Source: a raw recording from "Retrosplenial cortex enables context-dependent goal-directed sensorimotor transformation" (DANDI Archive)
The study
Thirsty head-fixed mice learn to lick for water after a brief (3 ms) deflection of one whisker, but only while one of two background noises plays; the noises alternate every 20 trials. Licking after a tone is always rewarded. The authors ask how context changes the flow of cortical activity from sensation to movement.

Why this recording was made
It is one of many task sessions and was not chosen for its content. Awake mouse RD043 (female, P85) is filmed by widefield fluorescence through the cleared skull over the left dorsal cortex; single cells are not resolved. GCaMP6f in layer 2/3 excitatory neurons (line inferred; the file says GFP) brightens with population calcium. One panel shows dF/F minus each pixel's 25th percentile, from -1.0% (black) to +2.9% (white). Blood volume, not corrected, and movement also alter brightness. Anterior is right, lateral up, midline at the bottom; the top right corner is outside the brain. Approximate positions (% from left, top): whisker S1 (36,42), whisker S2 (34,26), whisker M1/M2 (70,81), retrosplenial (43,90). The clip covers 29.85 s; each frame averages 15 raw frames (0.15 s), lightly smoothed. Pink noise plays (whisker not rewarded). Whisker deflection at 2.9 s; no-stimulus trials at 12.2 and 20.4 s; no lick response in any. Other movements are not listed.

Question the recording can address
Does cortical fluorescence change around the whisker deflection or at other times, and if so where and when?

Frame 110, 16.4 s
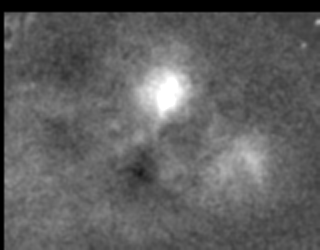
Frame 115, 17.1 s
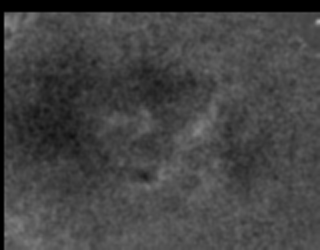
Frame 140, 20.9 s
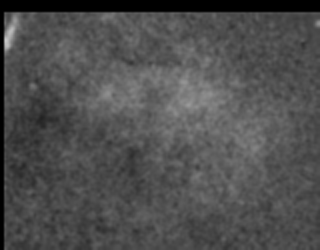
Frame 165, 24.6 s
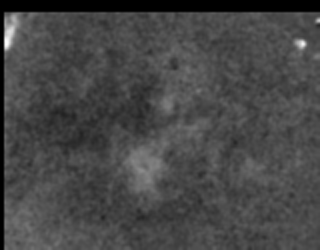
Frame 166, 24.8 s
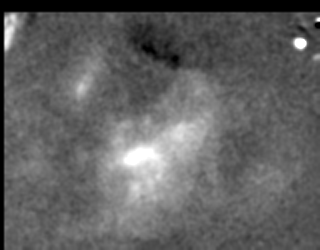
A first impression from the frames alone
Spontaneous sensory-frontal pairs appear topographically matched: as the S1 focus shifts from orofacial toward whisker cortex, its frontal partner shifts medially toward whisker motor cortex. Seen: at 14.4 s an anterior, orofacial S1 focus pairs with a lateral frontal focus. At 16.4 s a face S1 focus pairs with a more medial frontal focus. At 22.9 s the S1 focus lies closer to whisker S1 and its partner is the most medial of the three, nearest whisker M1/M2. The frontal site at 26.4 s matches the 14.4 s site and has only a weak, anterior sensory partner. Known: mouse S1 and M1 are topographically connected. Inference: these may be successive replays of one body-part-specific sensorimotor loop, not a single fixed face-frontal pair. The notes describe pairing and site changes but not this ordered relation. Few events and positions read by eye limit confidence.

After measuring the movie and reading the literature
Touch and movement cortex pair up in order
In one mouse filmed twice, and more weakly in a second but not clearly in a third, activity at a spot in face-touch cortex tended to occur together with a matching spot in frontal movement cortex, yet single events often broke the order.

Two tests came out against the finding or could not be run. Event by event, the proposed order is not significant in any movie: 10 of 14 events match here, and 33 of 50 across five GCaMP movies. Face video and touch mapping, needed to name body parts or causes, are not available.

What is seen is real but less tidy than written. From 14.7 to 16.35 to 22.95 s the S1 focus moves posteriorly and its frontal companion medially. But the first frontal spot lights up alone half a second before its S1 partner peaks. At 26.25 s the frontal spot returns to the 14.1 s site with a strong S1 partner about 0.25 mm from the one active at 22.95 s, not a weak anterior one. The 28.05 s event also breaks the order.

Averaged over the clip, ordered coupling is firm in this mouse. Moving a seed from whisker toward face S1 moves its frontal correlate from the whisker motor side toward the tongue-jaw side. The contrast of matched with mismatched pairs is 1.35, not reached in 181 circular shifts, and stays 1.09 without the claimed events. At the same sites it repeats in the second RD043 movie (0.77) and in RD041 (0.36), though in RD041 it depends on exact placement. It is borderline in one RD054 movie, absent in the other, and zero in the one GFP mouse. So it holds in 2 of 3 GCaMP mice and is strong in one. In both RD043 movies an intermediate S1 site has its own intermediate frontal partner; blur prevents telling a gradient from several nodes. It is present without band-pass filtering, and light smoothing or 0.15 s averaging cannot link sites millimetres apart. Small blood or movement contributions are not excluded, since no haemodynamic correction was applied and one unspecific measure, the peak slope, also appears in GFP.

The likely biology, inferred and untested here, is ordinary: topographic corticocortical wiring, perhaps engaged by unlisted face or whisker movements. The nearest paper I opened, from the same laboratory, shows ordered L2/3 projections and optogenetically evoked maps from S1 to motor cortex. The source paper plots coarse whisker and tongue-jaw seed maps of quiet activity. What remains is the unevoked, moving-seed form along the whisker-to-face axis, and a probable precedent, Vanni and Murphy 2014, could not be opened. Replay has no support: no sequence is shown to recur, and coupling peaks at zero lag. One S1 place with two frontal partners is the least explained part, and it rests on a single comparison.

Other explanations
1. Chance order of three events picked by eye: about 0.5 for the strict event order, 0.15 for the RD043 coupling. For: event tests above, two exceptions. Against: whole-clip contrast without the claimed events and in a held-out RD043 movie.
2. Blood volume or movement (0.07). For: no haemodynamic correction; vessel patterns are plain in several movies; frontal-peak slope is also negative in GFP (-0.65), and unfiltered GFP gives a tiny positive contrast (0.01, p=0.04). Against: normalised contrast zero in 1 of 1 GFP mouse; the coupling is fast and focal.
3. Proximity, smoothing or processing (0.05). Light smoothing and 0.15 s averaging cannot join sites 2.3-3.4 mm apart; posterior S1 is about equally far from both frontal sites; the contrast exists without band-pass filtering. Blur could make discrete nodes look graded.
4. A few fixed modules rather than a gradient (0.4, compatible). Intermediate coupling in RD043 argues for at least three positions.
5. Unlisted whisker, jaw or face movements as immediate cause (0.6, compatible). Needs face video; not testable here.
6. Replay of one loop: no evidence; no earlier sequence is shown to recur.

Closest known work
PMC11469677 (opened in passages), the nearest paper I opened: same laboratory, Rasgrf2 L2/3 and other lines. More lateral S1/S2 sites innervate more anterior motor cortex (L2/3 r=0.89, n=6 injections), and optogenetic stimulation with wide-field imaging gives a similar functional map. Same: ordered sensory-to-frontal map. Differs: evoked, within whisker S1/S2, mediolateral to anteroposterior. Left as new here: the order in unevoked task-session activity along the whisker-to-face S1 axis, with a mainly mediolateral frontal shift.
PMC4909937 (opened in passages): barrel seeds correlate with motor areas in awake mice; no ordered shift in the passages read.
PMC5328594 (opened in passages): barrel spikes linked to barrel and motor signals; seed maps reflect axonal projections.
PMC13313688 (source paper, opened in passages): coarse seed maps.
Vanni and Murphy 2014 (PMC6608481, not in the open collection): title reports spontaneous GCaMP3 mapping with extensive reciprocal connections between somatomotor areas. Probably the nearest result; not read, so even the remainder may be known.
PMC3556600 (abstract only): topography of rat SI and SII input to whisker motor cortex.

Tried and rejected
First automatic event search: its S1 mask lost anterior foci and picked unrelated peaks (rho -0.08).
Weighted-centroid seed regression: not significant in any movie (main p=0.16); the top-20% centroid smears the focal partner visible in the same call's maps. I replaced it with the site contrast, a choice made after seeing the maps, so only the other movies are a fair test.
Seed-to-peak slope: not used as proof because GFP also slopes.
Slow-band contrast: 1.44 in the main movie, not replicated (second RD043 0.18, p=0.24; RD041 0.12, p=0.20; RD054 -0.02 and -0.09).
Sensory-first order: lag peaks at zero in both RD043 movies; the lag asymmetries differ in sign.
2x2 event count: not significant in any single movie.

